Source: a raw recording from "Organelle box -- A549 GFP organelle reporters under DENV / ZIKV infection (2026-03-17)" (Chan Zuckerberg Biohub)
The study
Live human lung adenocarcinoma cells (A549), each well carrying one GFP-tagged organelle marker, were imaged in 3D every 6 h on a spinning-disk confocal, in two uninfected wells, a Dengue-virus well and a Zika-virus well. The collection allows organelle markers to be compared with and without infection. Nobody chose this recording for what it shows.

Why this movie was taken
It is one field of uninfected control well A5; the G3BP1 set has 17 uninfected, 9 Dengue and 9 Zika fields. Left, grey: GFP-tagged G3BP1, a stress-granule marker, as the archive's maximum projection, which may not span the cells' whole depth; gamma 0.7, fixed contrast, and the brightest parts can saturate. Right, grey: label-free phase of the same field, one plane, reconstructed from brightfield. Nuclei and membranes have no channel of their own here. 0.353 µm per pixel. Five frames, at 0, 6, 12, 18 and 24 h after the first frame; cells can move, divide or detach unseen between frames. No correction for bleaching, drift or focus was added. Fields of one well may overlap and are not independent replicates.

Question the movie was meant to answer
Without virus, how is GFP-G3BP1 distributed in the cells, and do its distribution or brightness, or the cells' number, shape or arrangement, change over 24 h?

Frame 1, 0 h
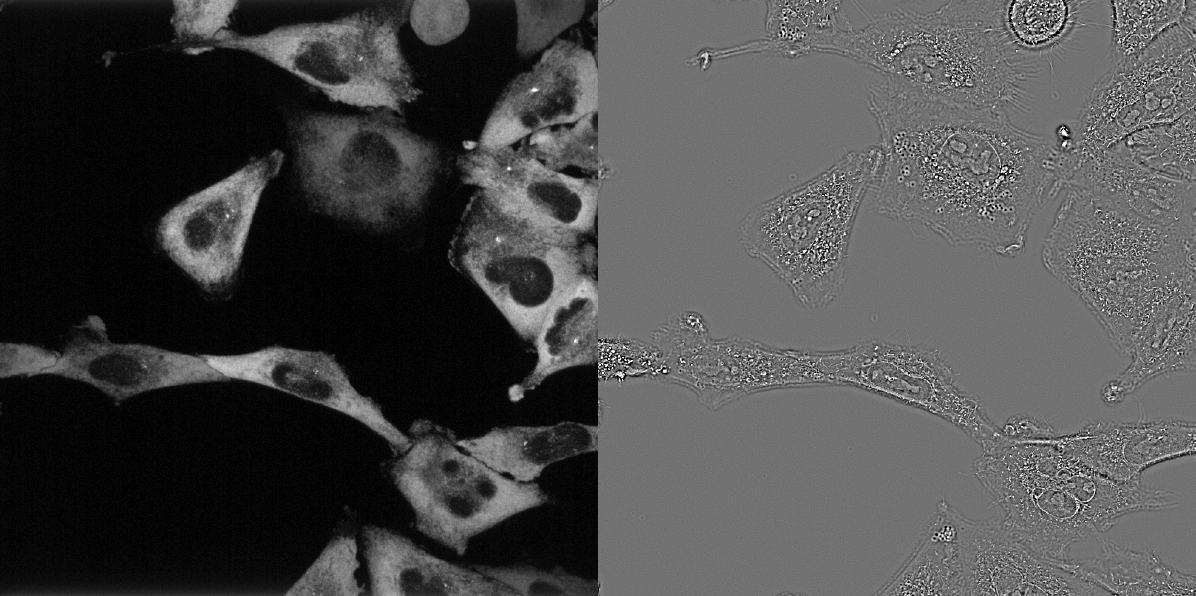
These A549 cells hold GFP-G3BP1 dispersed through their cytoplasm, as expected when most mRNA is being translated. G3BP1 is an RNA-binding protein. In other work, when stress halts translation initiation and ribosomes run off, it binds the exposed mRNA and condenses with it into stress granules. Dengue and Zika viruses are known to interfere with this response [PMC6613768], so this uninfected well shows what G3BP1 does without virus.

At 0 h the marker fills the cell bodies smoothly and leaves the nuclei dark, fitting a mainly cytoplasmic protein. Several cells carry a few tiny bright dots, some beside the nucleus, but none shows the many large granules of a strong stress response. The dots could be small condensates, tag aggregates or autofluorescent lysosomes; one marker cannot say.

Cells differ in signal: a broad, flat cell is much dimmer than its triangular neighbour, probably from lower expression, thinner cytoplasm, or both. The culture is sparse: a lone triangular cell and a chain of elongated cells touching at their tips are separated by open substrate, while a group at the right edge is already packed side by side. One rounded cell at the upper edge shows no dark nucleus and is ringed by fine fibres, so it is probably in mitosis. Another, lower cell has several separate dark compartments, suggesting a multilobed nucleus or several nuclei.

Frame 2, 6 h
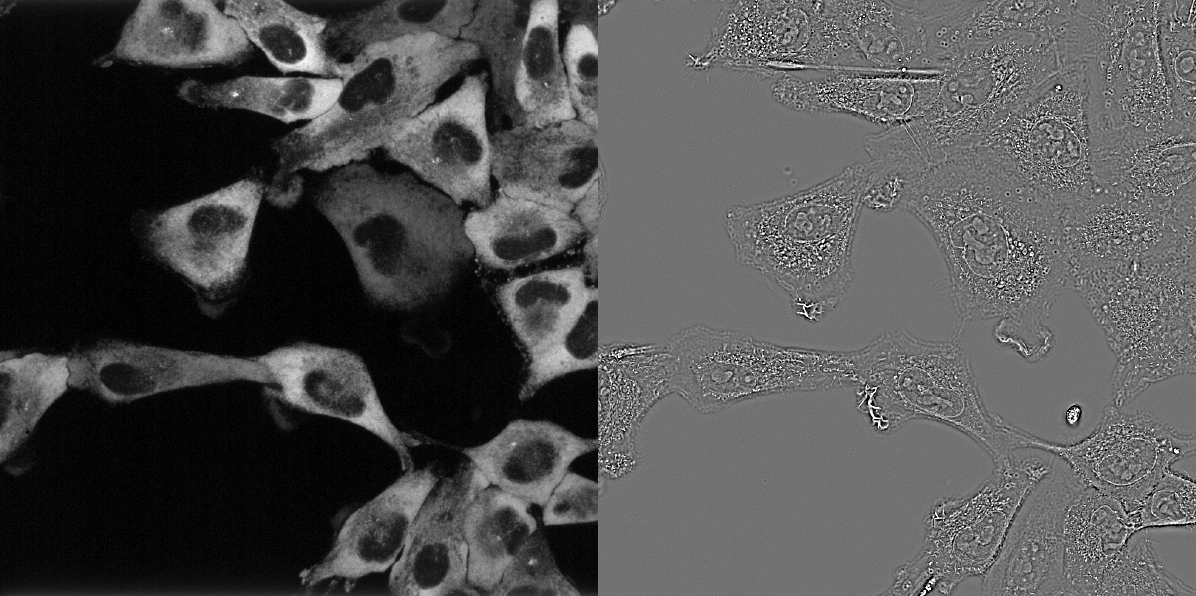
These unstressed cells keep moving and packing together while G3BP1 stays dispersed. It still fills the cytoplasm smoothly and leaves the nuclei dark, with only a few tiny dots in some cells, so no widespread stress-granule assembly is visible at 6 h.

The upper part of the field now holds more cells, with closely apposed borders. Migration from outside and division could both contribute. No rounded cell remains at the upper edge; finishing mitosis and respreading would fit, but its daughters cannot be traced across the gap.

Several cells show active edges. Sharp, curled structures in phase lie at the tips of the triangular and chain cells, and beyond the dim cell's lower edge, where one carries a faint G3BP1 outline. These are probably lamellipodial ruffles folding back. Cells at the right carry small G3BP1-positive specks along a thin margin that phase shows still belongs to the cell, so these are more probably tiny folds or blebs of the edge than remnants left behind by retraction. The broad cell remains dimmer than its neighbours, supporting a persistent difference in expression or thickness; its nucleus now looks indented.

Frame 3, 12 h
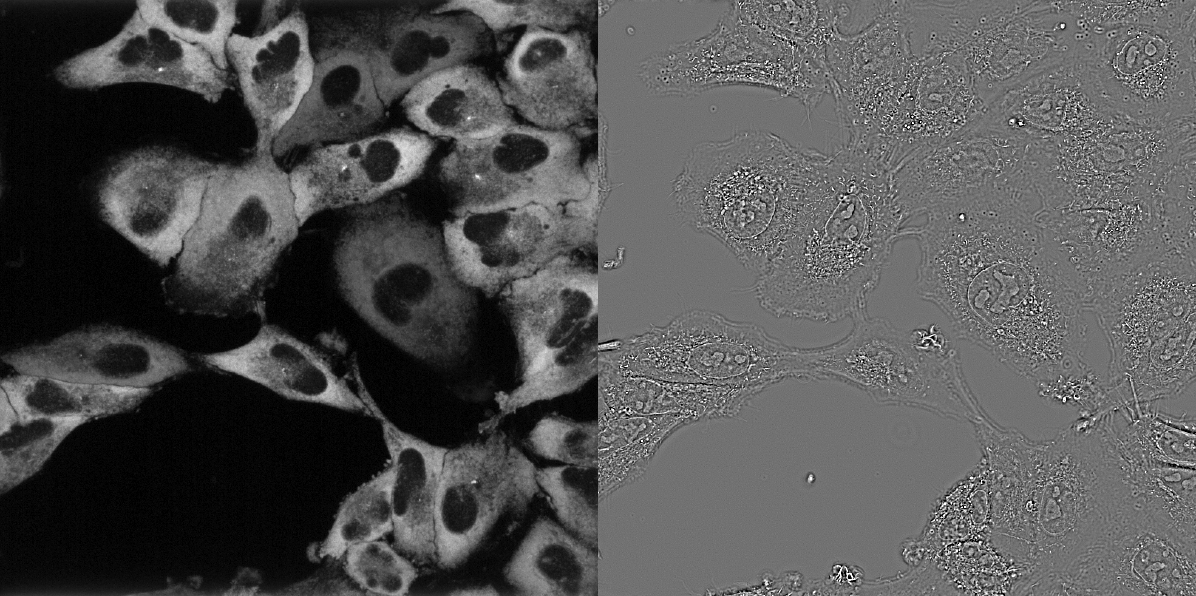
The cells keep rearranging into a more connected sheet while G3BP1 stays dispersed, so movement and new contacts bring no visible stress-granule response at 12 h. The marker remains smooth around dark nuclei, with only isolated bright dots, often one or a few beside a nucleus.

Where the triangular cell stood alone, two broad cells now share a long, narrow border. A neighbour may have moved in, or the triangular cell may have divided and its daughters spread; the 6 h gap hides which. The right-hand one of the pair spreads a wide lamella into the open space. G3BP1 is faint there, probably because the lamella is thin and holds little cytoplasm.

The dim cell stays dim, and its nucleus is now more oval with a fold, so the earlier indentation was changeable. Another cell contains many small G3BP1-free holes, probably vacuoles or lipid droplets, and a larger round one beside its nucleus that could be a micronucleus or a vacuole.

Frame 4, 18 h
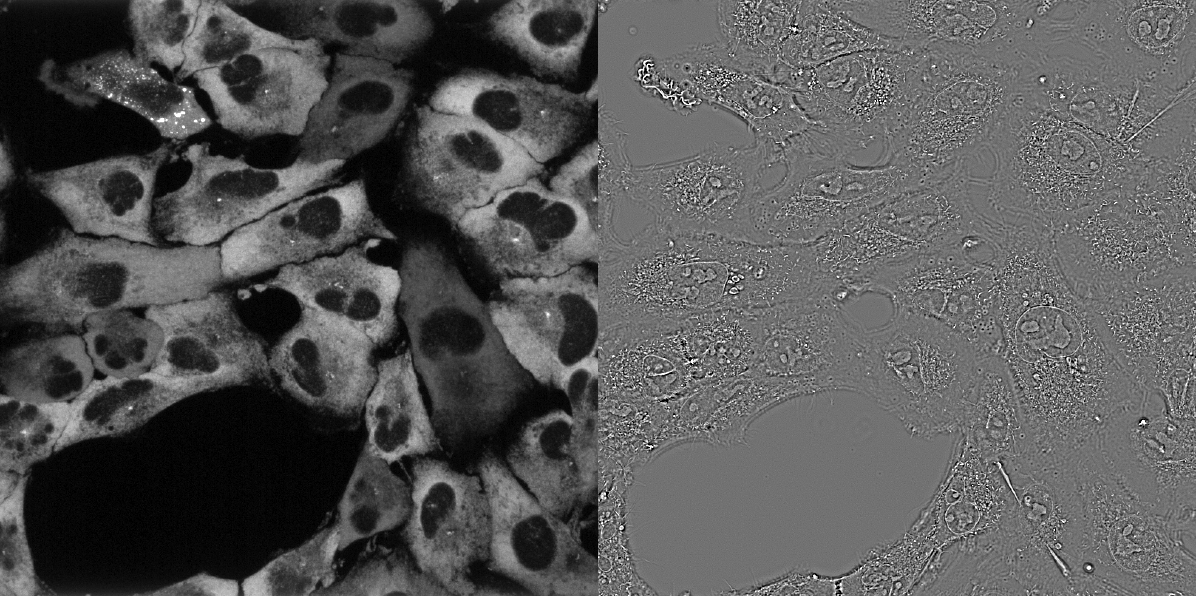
One cell at the upper left now carries many bright G3BP1 granules, the first stress-granule-like response here. The largest crowd toward one end and along its edge; finer ones pepper the opposite half, next to a ruffled or blebbing tip in phase. The diffuse G3BP1 is dim among the finer granules but about as bright as in neighbouring cells among the largest ones, so the granules need not have drained the diffuse pool. The cell is still spread and its nucleus and nucleoli look intact, so it is not plainly dying. Its neighbours remain smooth, so the trigger is probably private to this cell, such as damage or protein-folding stress, rather than the medium. An overlapping field of this well shows the same granules, so they are real, but tag aggregation is possible. The cell is probably the smooth, tapered one that bordered this open corner at 12 h; the 6 h gap hides when the granules formed.

Elsewhere the cells have packed into a nearly continuous sheet, by migration, division or both, leaving small holes and one large smooth-edged gap. The broad cell stays dim but is now angular among neighbours. The round body beside one nucleus apparently persists, about 4 µm across and as free of G3BP1 as the nucleus itself, which fits a micronucleus, though a vacuole is not excluded.

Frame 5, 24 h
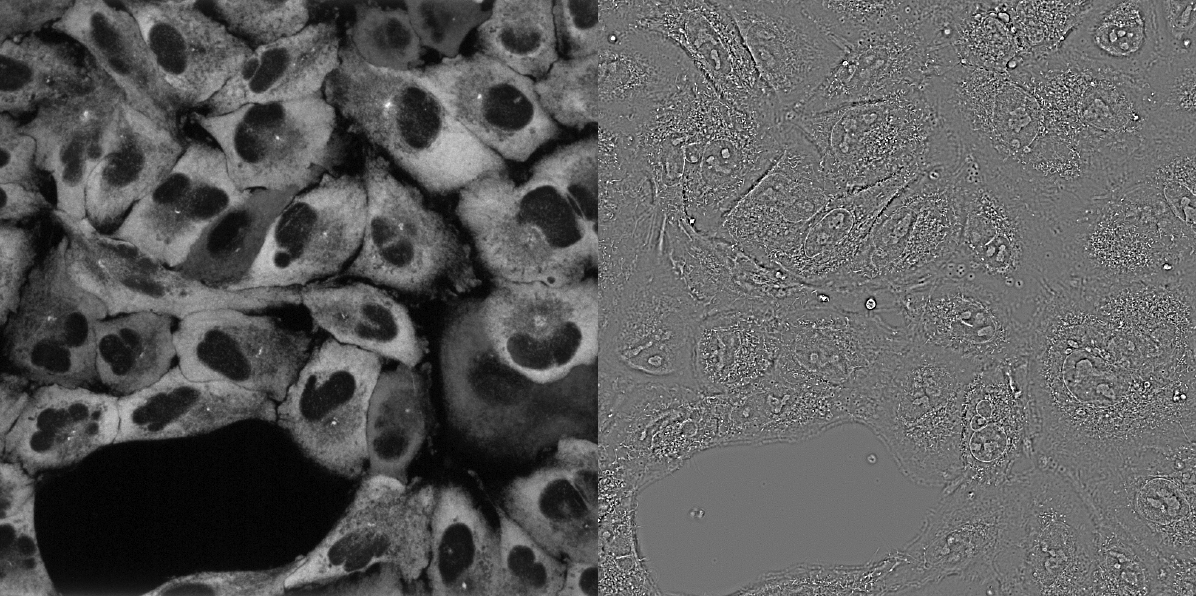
The sheet packs more tightly while G3BP1 remains dispersed, so crowding brings no shared stress-granule response by 24 h. The marker still fills the cytoplasm around dark nuclei, with isolated dots, and most cells are about as bright as before.

No cell now shows the crowded granules seen at 18 h, and smooth cells have filled the open corner beside which that cell lay. An overlapping field of this well, which reaches about 100 µm farther to the left and above, holds no such cell either. A short migration out of view is therefore unlikely, which leaves granules that dissolved as translation resumed, or a cell that died and detached; the gap hides which, so recovery is not shown.

Several small holes have closed or narrowed, and the large gap has lost about a fifth of its area as its upper border advanced by some 13 µm, probably by spreading and migration. At the right, a brighter cell with a crescent nucleus overlaps a broad dim cell, probably the one followed earlier. Phase outlines the dim cell's own nucleus beside the crescent one and shows no vacuole wall between the cells, so overlap in the projection is likeliest; engulfment cannot be excluded.

The round body persists, now against its nucleus, which fits a micronucleus, though a nuclear bleb is possible.

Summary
G3BP1 is a cytoplasmic RNA-binding protein. In other work it stays dispersed while translation runs and condenses with exposed mRNA into stress granules when initiation stalls. In these uninfected A549 cells it stayed dispersed around dark nuclei from 0 to 24 h, apart from isolated dots and one conspicuous cell. That cell, at 18 h, carried many bright granules; its diffuse G3BP1 was dim in one half but ordinary around the largest granules, so loss from the diffuse pool is not shown. No such cell was visible at 24 h, here or in an overlapping field reaching about 100 µm farther to the left and above. The granules may have dissolved or the cell may have died; its fate is unknown.

Meanwhile the culture filled its substrate. At 0 h, a lone cell and a chain of elongated cells touching at their tips lay beside a small packed group, and one rounded cell was probably in mitosis. Ruffle-like edges at 6 h and a broad lamella at 12 h suggest active motility. By 18 h the cells formed a nearly continuous sheet around one large gap, which had shrunk by about a fifth by 24 h. Migration, division and spreading could all contribute, but the 6 h intervals hide their shares.

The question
The movie answers this partly. Without virus, GFP-G3BP1 is mainly diffuse and cytoplasmic in all five frames. The median signal over cell-covered area varies by only about a tenth, with large differences between cells. The exception is the granule-bearing cell at 18 h. Visible cell number rises from about 20 to just over 40 and cell cover from roughly two-fifths to over four-fifths of the field. Arrangement shifts from sparse cells and chains beside a packed group (0–6 h) through broader contacts (12 h) to a packed sheet (18–24 h). Cells become more polygonal, with narrow shared borders.

Division cannot be separated from migration into the field. Saturation, projection depth and bleaching limit the brightness comparison, brief granules could be missed, and one field cannot represent the uninfected wells or show a viral effect. In two fields of the other uninfected well no cell showed a comparable cluster of granules, so such cells are probably rare without virus.

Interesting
1. One cell forms granules among smooth neighbours at 18 h. This could be private stress, early death or tag aggregation. I am confident the granules are real, since an overlapping field shows them too, but unsure of their identity: in A549 cells G3BP1 can also mark RNase L-dependent bodies [PMC10830107]. Imaging every few minutes, staining for TIA1 and poly(A) RNA, and adding cycloheximide, which dissolves G3BP1 condensates in other cells [PMC12216156], would test this.

2. Many cells carry one or a few bright dots beside the nucleus, some lying in a nuclear indentation, as at 24 h. They could mark a centrosomal aggregate, small condensates or autofluorescent lysosomes. The pattern is moderately clear; its cause is a guess. Pericentrin and LAMP1 staining, with untagged control cells, would distinguish these.

3. Several cells have lobed or apparently multiple nuclei, and one has a probable micronucleus (12–24 h). This could reflect chromosome missegregation, failed cytokinesis or nuclear deformation. The shapes are clear in the marker's shadow, but the origin is uncertain. A live DNA dye with frequent imaging through mitosis, plus lamin staining, would test it.

